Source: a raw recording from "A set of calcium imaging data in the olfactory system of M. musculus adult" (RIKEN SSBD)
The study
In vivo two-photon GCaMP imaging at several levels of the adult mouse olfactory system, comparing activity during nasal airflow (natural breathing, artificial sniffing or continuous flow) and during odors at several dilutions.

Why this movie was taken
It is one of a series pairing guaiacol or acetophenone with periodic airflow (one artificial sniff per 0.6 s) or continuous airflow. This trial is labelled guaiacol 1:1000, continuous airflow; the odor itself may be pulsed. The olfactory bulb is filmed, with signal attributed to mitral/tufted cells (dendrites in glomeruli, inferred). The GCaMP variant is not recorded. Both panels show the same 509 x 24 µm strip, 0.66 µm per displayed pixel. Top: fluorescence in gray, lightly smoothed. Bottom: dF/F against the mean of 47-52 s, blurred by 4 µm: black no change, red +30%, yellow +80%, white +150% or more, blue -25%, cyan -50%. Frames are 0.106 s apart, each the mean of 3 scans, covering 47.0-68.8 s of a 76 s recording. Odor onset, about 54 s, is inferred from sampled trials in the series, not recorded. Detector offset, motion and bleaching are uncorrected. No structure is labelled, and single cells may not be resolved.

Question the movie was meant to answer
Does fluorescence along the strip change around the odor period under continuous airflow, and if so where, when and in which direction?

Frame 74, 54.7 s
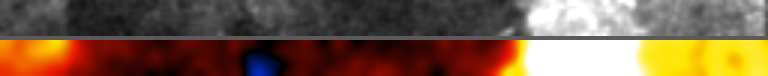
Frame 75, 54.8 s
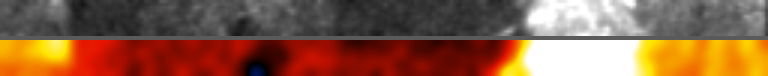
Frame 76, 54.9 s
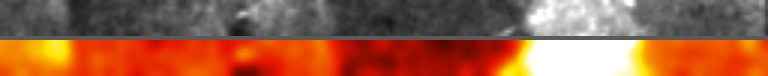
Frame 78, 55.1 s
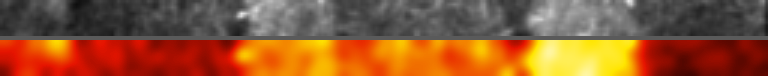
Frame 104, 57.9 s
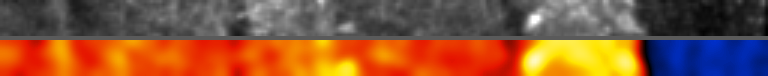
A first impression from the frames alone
A single fast transient turns into about 10 s of nearly rhythm-free suppression and then recovers fully. Seen: calcium exceeds 100% at 54.6 s, is about 15% by 55.1 s and below baseline from about 55.5 s. It reaches about -20% with hardly any 0.6 s modulation although its neighbour pulses strongly, then returns to baseline by about 65.8 s. Recovery makes bleaching unlikely, and the sharp border with an excited neighbour makes shared movement unlikely. If pulsed lateral inhibition from the neighbour caused it, some rhythm or a weakening with the neighbour's adaptation would be expected; instead it deepens as the neighbour fades. Guess: tonic inhibition or loss of resting sensory drive.

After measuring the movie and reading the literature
Guaiacol silences one airflow-driven glomerulus for seconds
In three of three guaiacol recordings from one strip of mouse olfactory bulb, the same glomerulus rose briefly and then stayed below its resting level for about 8-12 seconds, and in the single recording with rhythmic airflow its airflow rhythm vanished and came back; the cause is untested.

What cannot be settled comes first: there is no blank trial, dilution, sensory-terminal or glutamate recording, and the airflow-rhythm claim rests on one trial.

The far end of the strip behaves as one unit with a sharp border, presumably one glomerulus (inference). In movie 134 it rises to about +105% at 54.6 s, crosses baseline by 55.5 s, settles at -17 to -20% and is back at baseline by 65.5-67 s. Its modulation at 0.6 s is about 3% of its neighbour's. The dip is about ten baseline standard deviations and is visible in raw fluorescence. Sustained suppression occurs in 3 of 3 guaiacol movies (8.3, 8.0 and 11.9 s below -10%) and 0 of 3 acetophenone movies, in which the same region follows the pulses. The three-scan averaging and the excerpt cannot create this; the baseline choice affects the stated depth.

Under periodic airflow this region has the largest airflow rhythm of six. Guaiacol cuts it from 0.253 to 0.006, and it returns to 0.219, while region D keeps its rhythm, so the airflow had not stopped. The signal falls below the normal troughs between sniffs. Ongoing airflow-related activity is therefore lost as well as the odor response. That is seen, in 1 of 1 such trial; with acetophenone the rhythm survives, 1 of 1.

Several measurements limit the interpretation. In the periodic trial the first guaiacol peak is no larger than an ordinary sniff, so the burst is distinct in only 2 of 3 movies. Under continuous flow the region's early, large first peak occurs with acetophenone as well, so it need not show guaiacol sensitivity and may partly reflect the flow pulse. Region C also loses most of its airflow rhythm and does not regain it in the excerpt (all). No rebound accompanies recovery.

The neighbour is an unlikely inhibitor: in 136 it falls below baseline at 57.9 s while the far region stays silent, and their slow signals hardly correlate. Loss of sensory drive, by adaptation, depolarization block or receptor antagonism, is the best-supported guess at about 55%; inhibition within the bulb remains close at about 35%, and a negative correlation with region D in 3 of 3 movies fits it. Published work supports both: reduced glutamate with mitral/tufted suppression (PMC8059884), and adaptation or inhibition arising in the bulb (PMC8474650; PMC11908152).

Odor suppression after excitation is known. What is left as new is the odor-specific, reversible loss of one glomerulus's airflow rhythm, in one strip and presumably one animal. The source paper could not be read, and the file name suggests it may plot these traces.

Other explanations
(a) Sustained inhibition of mitral/tufted cells in the bulb, intraglomerular or from other glomeruli: about 35%. For: it can erase rhythm and lower rest; suppression outlasts the pulses (which stop near 60.4 s); F correlates negatively with D in 3 of 3 guaiacol movies (-0.71, -0.86, -0.71). Against: D may only share odor clearance, and in 3 of 3 acetophenone movies D and B respond strongly without F being suppressed. Test needed, not possible here: GABA block.
(b) Inhibition by neighbour E specifically: about 3%. Against: F stays near -0.4 for over 5 s after E goes below baseline in 136; correlations of F with E -0.04, -0.10, +0.17 in 3 movies.
(c) Receptor-level antagonism or inverse agonism: about 25% (counted in the best explanation). For: size of the first peak is no more than an airflow sniff in 136, and under continuous flow F's first peak is alike for both odors, so the burst could be flow-driven. Against: the first decay is slower than a normal sniff's, suggesting some added excitation.
(d) Fixed post-burst undershoot of cell or indicator: about 3%. Against: ten large acetophenone responses give dF/F below -0.1 for only 0.2-1.7 s.
(e) Motion, focus, bleaching, display: under 4%. Against: odor specific in 3 of 3 versus 0 of 3, sharp border, recovery.

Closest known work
Nearest, opened: PMC8059884. Mouse mitral/tufted glomeruli; suppressive calcium responses nearly always accompanied by reduced glutamate input; biphasic glutamate responses in 3.5% of glomerulus-odor pairs; proposes sensory adaptation, receptor inhibition or loss of external tufted drive. Same: kind of response and candidate causes. Left as new: one odor, in 1 of 1 periodic trial, reversibly erasing a glomerulus's airflow rhythm for many seconds; not seen in the passages read.
Others opened: PMC11908152, reduced responses of sensitive glomeruli at high concentration, attributed to inhibition and not rapid adaptation. PMC8578712, suppression persists under GABA-B block and is eliminated by APV+NBQX. PMC8474650, bulb output adapts while input stays stable. PMC13116878, resting glomerular activity depends on airflow and sensory spiking. PMC7378796, sniff-locked resting signals. PMC3610170, passages read not close.
Not opened: PMC6666444 (Lecoq 2009; attempted, not in open collection) and Inagaki 2020 (cited): leads only.

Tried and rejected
Rejected or withdrawn: 'most odor-sensitive glomerulus' (no dilutions; F leads or ties in acetophenone too); 'one odor pulse is enough' (pulses continued, so not tested); 'strong burst always precedes silence' (2 of 3); neighbour-driven inhibition by correlation and the 136 trial. An absolute floor across movies was tried from the gray panel, but the fitted offsets differ (about 200-330), so none is claimed. Shift tracking on the D-F crop jumped with activity and was dropped. The first motion script failed and was rerun. An earlier quoted correlation of 0.97 used the best of four lags; without lag, dip only, it is also 0.97.
Projection, averaging and excerpting: each frame averages 3 scans (0.106 s), which cannot create a dip of 8-12 s but makes one-frame onset order weak. dF/F uses 47-52 s as zero; under periodic airflow that zero includes airflow activity, so -42% in 136 and -20% in 134 are not comparable as depths. The excerpt contains recovery of F but not of E and C.

